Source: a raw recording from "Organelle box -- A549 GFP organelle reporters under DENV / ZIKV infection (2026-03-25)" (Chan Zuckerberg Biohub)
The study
Live human A549 lung adenocarcinoma cells, each well carrying one GFP-tagged organelle marker, were imaged in 3D every 6 h on a spinning-disk confocal in four conditions: two uninfected wells, one Dengue-infected and one Zika-infected well. This is one field of many, not chosen for what it shows; the collection lets organelles be compared with and without infection.

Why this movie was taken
It is an uninfected control field (well B1) for the NPM1 marker. Left: GFP-tagged NPM1, a nucleolus marker, as the archive's maximum projection, which may not span the cells' whole depth; shown at reduced size with gamma 0.7, and the brightest parts can saturate. Right: label-free phase reconstructed from brightfield, one plane of the same field. Scale 0.353 µm per pixel. Only 4 frames, at 0, 6, 12 and 18 h after the first; in infected wells filming began a few hours after virus was added. Cells can move, divide or detach unseen between frames. Contrast is fixed; bleaching, drift and focus are uncorrected. No channel reports infection.

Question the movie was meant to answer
Without virus, what do the NPM1 signal and the cells look like over 18 h, and what, if anything, changes, as a baseline for the infected wells?

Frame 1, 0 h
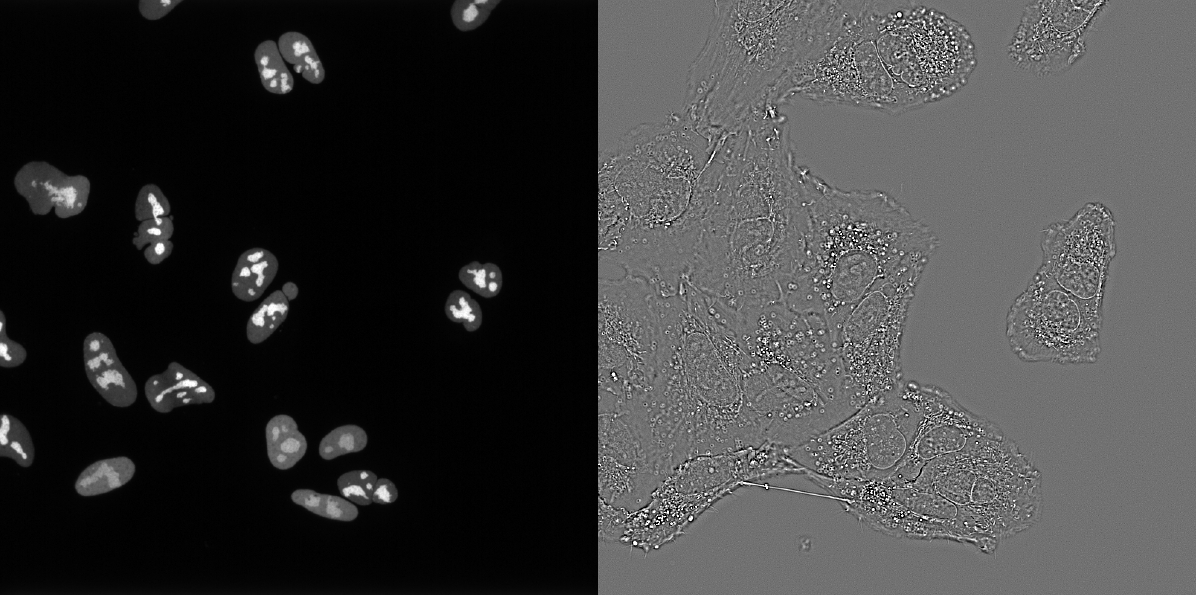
These A549 cells are building ribosomes in their nucleoli, and the GFP-NPM1 they carry marks where. From other work, NPM1 forms pentamers that condense with rRNA and ribosomal proteins into the granular component, the outer nucleolar layer where pre-ribosomal subunits mature. NPM1 exchanges constantly with a nucleoplasmic pool, and nucleolar stress often shifts it toward that pool. Dengue and Zika replicate in the cytoplasm, but some of their proteins can enter nuclei; Zika capsid reaches nucleoli and disrupts them in neural cells (PMC5709411). This uninfected field therefore shows how much NPM1 varies without virus.

The cells are in interphase: they lie flat in a patch with free edges, plus a separate pair, and every visible nucleus keeps discrete nucleoli, with none showing the dispersed NPM1 expected in mitosis. Most nuclei hold several irregular, partly fused nucleoli about 6 to 7 times brighter than the nucleoplasm, fitting active ribosome production, though GFP cannot measure rRNA synthesis. In four cells near the lower edge of the patch the contrast is only about 2-fold: their nucleoli are dimmer and their nucleoplasm brighter, while the total per nucleus is like that of their neighbours. They therefore seem to partition NPM1 differently rather than simply carry less of it. Some nuclei are lobed, and one has a small round body beside it without a nucleolus, probably a micronucleus or bleb. Such irregularity is common in this aneuploid cancer line, so it is part of the baseline.

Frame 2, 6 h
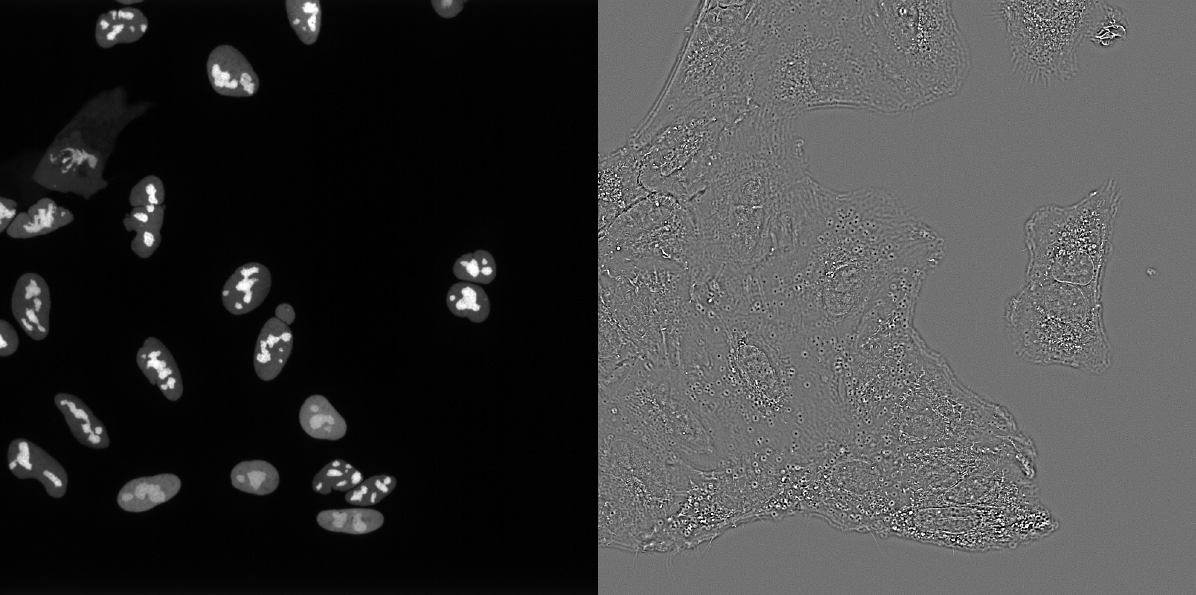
One cell at the upper left has lost confinement of NPM1 to its nucleus, probably because its nuclear envelope has opened: the protein now fills a broad, angular cell body, leaving a tangle of bright threads at its centre. The threads look like persisting nucleolar material, some 15 times brighter than the rest of the cell. In other work NPM1 coats mitotic chromosomes (PMC4032110), so early mitosis with nucleolar remnants remains possible. However, likely mitotic cells in other uninfected fields of this experiment hold nearly uniform NPM1 around dark, plate-like chromosomes and no threads, whereas a thread-bearing cell elsewhere still shows a lobed nuclear outline. That favours interphase rupture, a known, repairable event (PMC8657813). The spread shape does not decide it, since some of those mitotic cells are spread too. The deeply bilobed nucleus seen here at 0 h is the likely parent, but the link is uncertain across 6 h, and no division is seen.

The other visible nuclei keep discrete nucleoli that have changed shape, probably by fusing, separating and rotating with the nuclei, as expected of liquid-like condensates. The lower-edge group still has weak nucleoli against a brighter nucleoplasm, so that looks like a lasting cell-to-cell difference rather than a passing stress. The trilobed nucleus persists, as does the small round body beside another nucleus, now somewhat larger. Meanwhile, cells have migrated and spread at the patch's free edge, and cells cover about 60% of the field, up from 54%.

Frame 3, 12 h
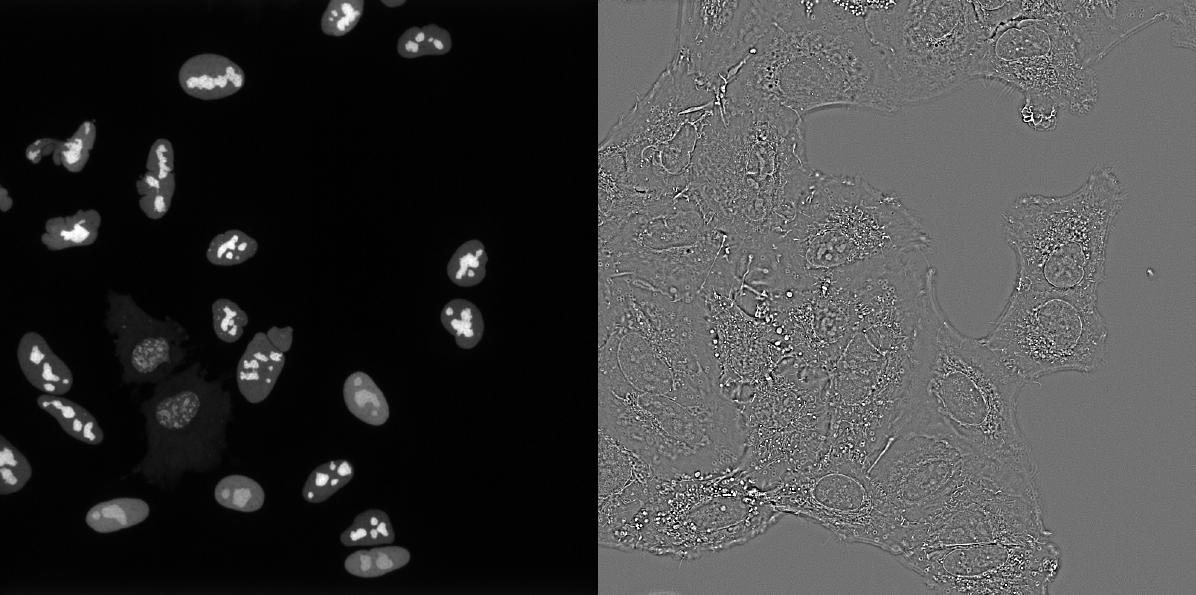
Two neighbouring cells inside the patch are probably sisters leaving mitosis and rebuilding their nucleoli. NPM1 fills both spread cell bodies at about a fifth of its nucleoplasmic level, while each rounded nucleus holds about twenty small foci instead of a few large nucleoli. From other work, such foci fit prenucleolar bodies, which assemble at the end of mitosis and coalesce into nucleoli (PMC5705821), here as cytoplasmic NPM1 is presumably reimported. The elongated nucleus there at 6 h is gone, making it a likely mother, though the division went unseen. Two nearby small nuclei with compact nucleoli and scattered tiny foci may be a slightly older pair; the large oval nucleus next to them at 6 h is also gone and is their likely mother.

Near the lower edge, two adjacent nuclei have moved apart and now hold fewer, larger nucleoli, consistent with coalescence. The weak-nucleolus cells remain unchanged in character. Where NPM1 was dispersed at 6 h, a misshapen, nearly divided nucleus now confines it. If this is the same cell, the dispersal was reversible, and finding one lobed nucleus rather than two rounded daughters favours a repaired rupture, though a failed division could also leave such a nucleus. The small nuclear body has enlarged and become notched.

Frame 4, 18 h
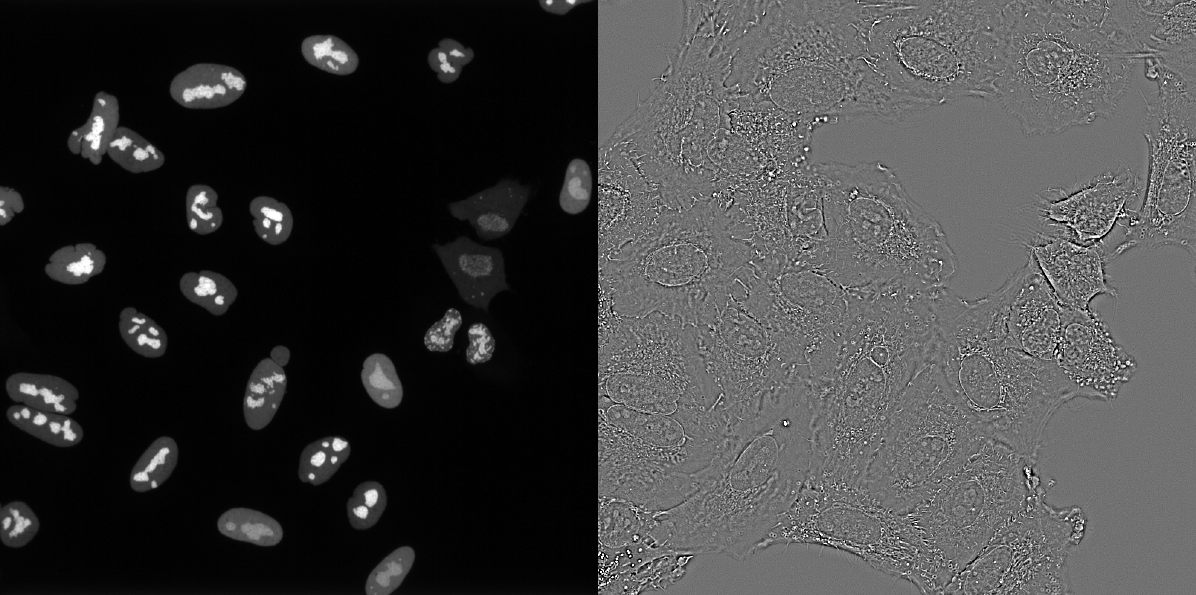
The once-separate pair has probably divided twice over: four cells now occupy its place, touching the patch, in two sister pairs caught at different steps of nucleolar rebuilding. In the upper pair, NPM1 still fills the cytoplasm at about a third of its nucleoplasmic level, and the small nuclei hold no large nucleoli. In the lower pair it is mostly back in the nuclei, which are larger, in many foci and short strands that have yet to merge. This ordering fits reimport followed by coalescence, though the divisions went unseen.

Inside the patch, no cell keeps the dispersed NPM1 seen at 12 h; the nuclei nearby have a few large nucleoli. If the earlier sisters are among them, rebuilding finished within 6 h, which favours mitotic exit over lasting stress. The trilobed nucleus is no longer recognisable; two smaller nuclei flank its former place and may be its daughters, a tentative link. The small nuclear body has become rounder and smaller, still without a nucleolus, and its NPM1 has dropped to about three-quarters of the level in the adjacent nucleus, having matched or slightly exceeded it before. It may now import or retain the protein less well, or simply be thinner. The remaining weak-nucleolus cells keep their pattern, and another cell of this type has come into view near the four daughters.

For the infected wells, then, cytoplasmic NPM1 or scattered foci alone need not mean infection, especially in adjacent pairs.

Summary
A549 cells keep nucleoli as NPM1-rich condensates where ribosomal subunits mature; from other work, mitosis dissolves them and daughter cells rebuild them. At 0 h every visible nucleus had discrete nucleoli, most bright and irregular, but weaker in four cells near the lower edge. At 6 h one spread cell had NPM1 throughout its body and bright threads at its centre, more like nuclear rupture than mitosis. At 12 h two neighbours, probably sisters, had faint cytoplasmic NPM1 and about twenty small foci per nucleus, as expected when nucleoli re-form. At 18 h the nuclei in that area had a few large nucleoli, while the formerly separate pair had become four cells, probably by two divisions, with one sister pair further along in rebuilding. Meanwhile cell cover grew from about 54% to 79% of the field and visible nuclei rose from about 20 to 27, through probable division and cells entering the field. No division itself was filmed.

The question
Partly answered. Without virus, most cells confine NPM1 to their nuclei and concentrate it in a few large nucleoli in all four frames, while nucleolar shape and number change and the population grows. In most nuclei, nucleoli stay about 6 times brighter than nucleoplasm throughout. The main departures are cytoplasmic NPM1 with foci in paired cells (12 and 18 h), most simply explained by mitotic exit, and dispersed NPM1 with threads in one cell (6 h), probably a ruptured nucleus. Both patterns recur in other uninfected fields of this experiment. Weak nucleoli and lobed nuclei are also part of the baseline. No field-wide loss of nucleoli or release of NPM1 appears. One field and 6 h gaps cannot give division rates, the duration of dispersal or small intensity trends, and the infected wells are not shown here.

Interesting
1. The separate pair apparently divided within the same interval, yet its daughter pairs at 18 h differ in nucleolar rebuilding. The original two may be sisters sharing inherited cell-cycle timing. Moderately confident of the divisions, less so of the kinship. Imaging every 5–10 min with a histone or FUCCI marker would test both.

2. Weak-nucleolus cells keep their pattern throughout: four are recognisable through 12 h and probably three at 18 h, with no visible division among them, plus one newly in view. Their nucleoli are only about twice as bright as their nucleoplasm, against about six times in other cells, yet total NPM1 per nucleus is similar, so altered partitioning fits better than low tag expression. Clonal origin or lower rRNA synthesis could underlie it. The persistence is fairly secure, the cause unknown. Endogenous NPM1 staining, 5-EU labelling of nascent RNA and lineage tracking would separate these.

3. The small nuclear body has no nucleolus for 18 h while changing shape, and its NPM1 matches or slightly exceeds the nucleoplasm until 12 h, then falls to about three-quarters of it. It may lack active rDNA, with an envelope that still retains NPM1 but perhaps imports it less well at the end. Low to moderate confidence, since it may be a bleb joined to the nucleus and thickness affects the signal. rDNA FISH, UBF and lamin staining, and full 3D stacks would show which.

